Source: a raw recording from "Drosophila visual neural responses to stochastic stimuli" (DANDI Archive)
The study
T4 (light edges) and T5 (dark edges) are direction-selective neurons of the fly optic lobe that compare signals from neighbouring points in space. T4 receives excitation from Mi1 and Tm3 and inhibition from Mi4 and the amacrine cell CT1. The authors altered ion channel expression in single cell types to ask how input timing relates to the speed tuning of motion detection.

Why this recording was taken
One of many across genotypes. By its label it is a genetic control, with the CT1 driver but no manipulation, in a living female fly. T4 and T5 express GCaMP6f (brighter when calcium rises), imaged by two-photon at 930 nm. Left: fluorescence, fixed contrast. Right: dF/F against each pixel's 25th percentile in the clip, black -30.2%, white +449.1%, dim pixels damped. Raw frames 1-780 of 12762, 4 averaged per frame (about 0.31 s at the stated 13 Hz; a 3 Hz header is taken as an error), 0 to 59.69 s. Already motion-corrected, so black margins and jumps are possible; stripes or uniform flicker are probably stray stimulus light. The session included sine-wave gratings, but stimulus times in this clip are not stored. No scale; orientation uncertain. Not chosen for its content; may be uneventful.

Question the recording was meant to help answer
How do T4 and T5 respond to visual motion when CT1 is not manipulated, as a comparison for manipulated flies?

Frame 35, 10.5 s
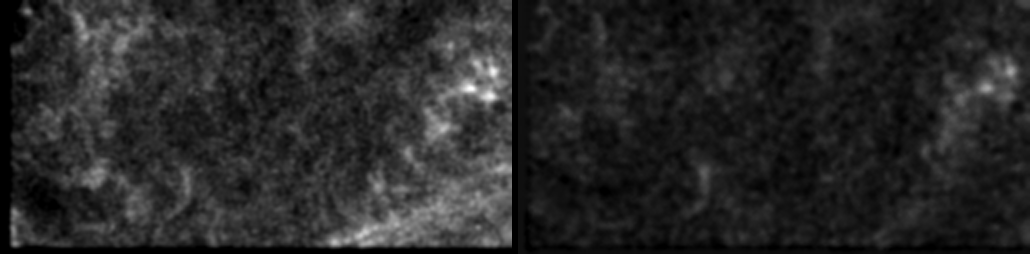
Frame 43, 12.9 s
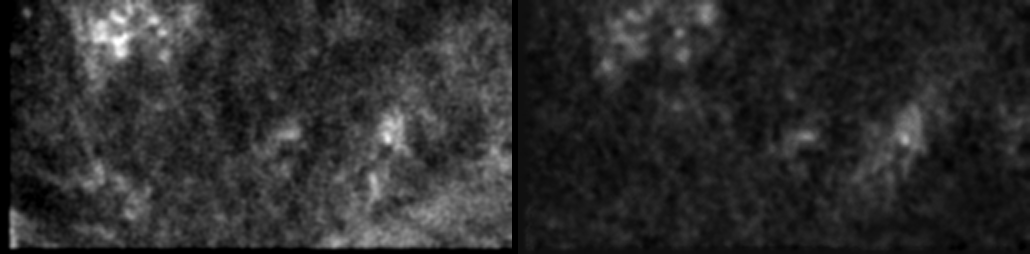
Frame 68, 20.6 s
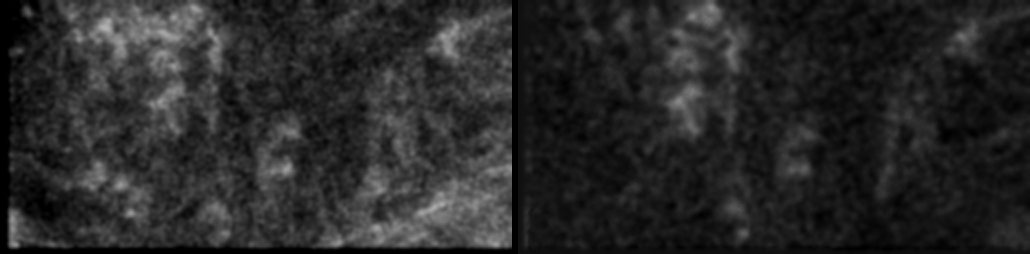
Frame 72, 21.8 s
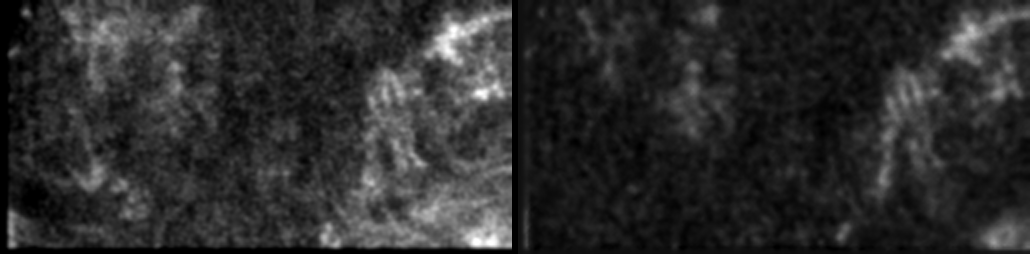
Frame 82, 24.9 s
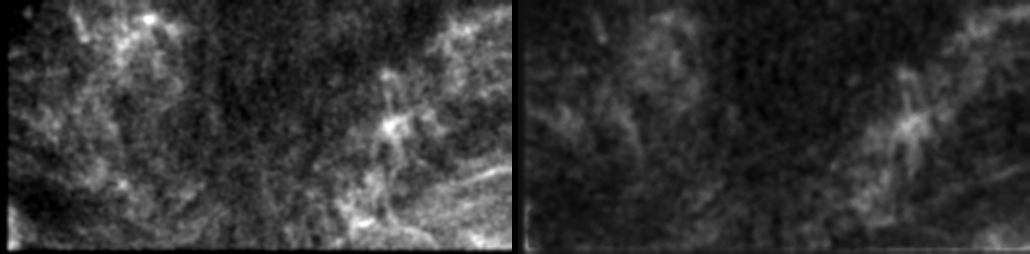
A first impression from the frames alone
A fixed corner group becomes active before the travelling sweep starts on the opposite side. Frames show this group brightening at 9.2-9.5 s, while the first travelling front starts at the far outer end only at 10.8 s. It stays bright to about 12.0 s, longer than a single brief transient. Much the same spots return at about 37.2 s, at 46.5-48.0 s and from 57.2-57.8 s, the last again before the outer site flares at 59.4 s. So the group is active before a sweep toward the band and also during or after sweeps away from it. If all T4/T5 cells here were driven only by one edge passing their receptive fields, cells at the end of the path should not lead. Inference: another direction layer, cells viewing an earlier part of the stimulus, or a response to stimulus appearance rather than motion. The lead looks longer at the end (about 2.2 s) than at the start (about 1.3-1.6 s), which would be odd for a purely clock-locked response.

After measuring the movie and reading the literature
Corner spots brighten before a sweep, stimulus-locked
In a fly's motion-detecting brain area, a group of spots reaches half brightness about a second before the far side does in two sweeps; activity in six flies follows a shared schedule, so this is probably part of an ordinary response to the same moving stimulus, though when the stimulus really entered view could not be established.

The test most needed came out unfavourably: I could not show that an edge was on the screen before the corner spots rose. Dark-region light, my only clock, was detected before the corner's 9.23 s in 0 of 3 flies, and a ramp fit preceded it in 1 of 3. A dim ramp is detected late, so early entry is neither shown nor excluded.

The brightening itself is real. The spots rise from 9.2 s, stay bright to about 12 s, and return with similar patterns (correlation 0.71-0.90) in three later episodes. A further episode at 21.5-25.5 s uses largely different pixels. By half-rise the corner leads the outer site in 2 of 2 sweeps, by 0.75 and 1.40 s. By first detectable rise it leads in 1 of 2, because the outer site rises weakly at 8.92 s. The longer second lead is two frames in one fly.

The clip is a one-minute excerpt, each frame averaging four raw frames (0.31 s). Averaging blurs onsets and cannot resolve the first-sweep order of 8.92 versus 9.23 s, one frame apart. It could not create the spots or a lead of 2-5 frames. The percentile baseline scales amplitudes, but the spots are visible in raw fluorescence. A single plane may overlay several cells or layers in one spot. Only one such sweep is complete.

One premise fails: the travelling path ends beside these spots at 13-14 s, across a sharp border, so they are not its last cells. T4/T5 terminals form adjacent, differently tuned, retinotopic layers (PMC8769539). That the strip is another layer is inferred.

Stimulus locking rests on shared timing. Tissue onsets agree within about 1.3 s in 6 of 6 flies for the third and fifth onsets, and 5 of 6 for the first. Repeatable early pixels, tested on held-out data against random shifts, occur here and in 3 of 5 other flies; 2 fail (p=0.083, 0.073). They are not shown to be the same anatomical group, and in this fly early pixels are barely commoner on the right (56% v 51%).

Measurements against my reading also include small bumps in the spots at 33-35 s, which fit an appearance response; spot B staying active at 39-43 s; and late timing in the third sweep not shared by other flies. Against pure brightness, the main peaks come at 36-38.5 s and published control cells hardly answer flashes.

I rate ordinary spatial order in a stimulus-locked response at 65%. Cause and layer are untested. The source paper was unavailable.

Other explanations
The first five are exclusive and, with the 65% above, sum to 100%.

1. Response to stimulus appearance or overall brightness, 20%. For: onset close to the shared schedule; plateau of about 2.5 s; small bumps of 0.41-0.56 in spots A-C at 33-35 s, when the third sweep begins; dark-region light not detected first. Against: those bumps are far below the peaks of 1.7-2.8 at 36-38.5 s; A-C are near baseline at 14-20 s (0.06-0.09). B stays at 0.90 at 39-43 s, so quiet during the bright period is not consistent.

2. Unusually broad edge responses in both directions, 8%. For: 2.46 s duration. Against: several cells or layers per spot would look the same; not repeated in 2779.

3. Spontaneous, state-dependent or predictive activity, 3%. Against: schedule shared across flies.

4. Motion, focus or dF/F artefact, 2%. Against: raw signal, same spots, small shifts.

5. Other, 2%.

Within the main account: receptive fields beyond the outer end of the map, so early one way and late the other. A and C are late in sweep 3 (36.5 s), but corner spots rise during sweep 4 (45.9-46.2 s), and early pixels of the other flies are not consistently late in sweep 3. As a full account, unlikely.

Separate question, a real lengthening of the lead: the change is 0.65 s, two averaged frames, in 1 pair in 1 fly. Not established.

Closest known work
Nearest: PMC8769539 (opened). GCaMP6f in T4/T5 terminals with ON and OFF edges; retinotopic, layers A-D with different tuning. Same: the organisation that could put an early strip beside a travelling one. Differs: the passages read report no group leading the sweep. Left as new: only the timing of this group in this recording, with repeatable early pixels in 3 of 5 others; no new principle.

PMC13211874 (opened): T4/T5 recordings always begin with ON and OFF edges in four directions for ROI selection; control T4/T5 hardly respond to full-field flashes. Supports a probe-edge reading and weighs against pure brightness. Differs: other lab and question.

PMC10522332 (opened): light and dark edges used to sort T4 and T5 ROIs. Differs: no spatial timing in the passages read.

PMC5047565 (opened): directions of grating motion activate specific lobula plate sublayers. Differs: no lead in the passages read.

PMC5582866 and PMC6917495 (abstracts only): directional mechanisms of T4/T5; no such timing mentioned.

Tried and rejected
- Stray light as a stimulus clock: tissue percentiles and the main movie's dark patch are contaminated. Off-tissue regions in three other flies gave fitted starts of 8.6, 9.9 and 10.3 s and threshold onsets at or after the corner's. Halves of one region disagreed by up to about 3 s in 2779. Rejected as evidence that the edge came first.
- Early pixels chosen by earliness in the first sweep, right side imposed: circular. Replaced by the held-out test with a shift null and no side restriction, which two flies failed.
- Mirror symmetry, early one way and late the other: not general.
- Path timing at 58-60 s in other flies: the path was often not reached by clip end.
- Longer plateau as a general feature: reversed in 2779.

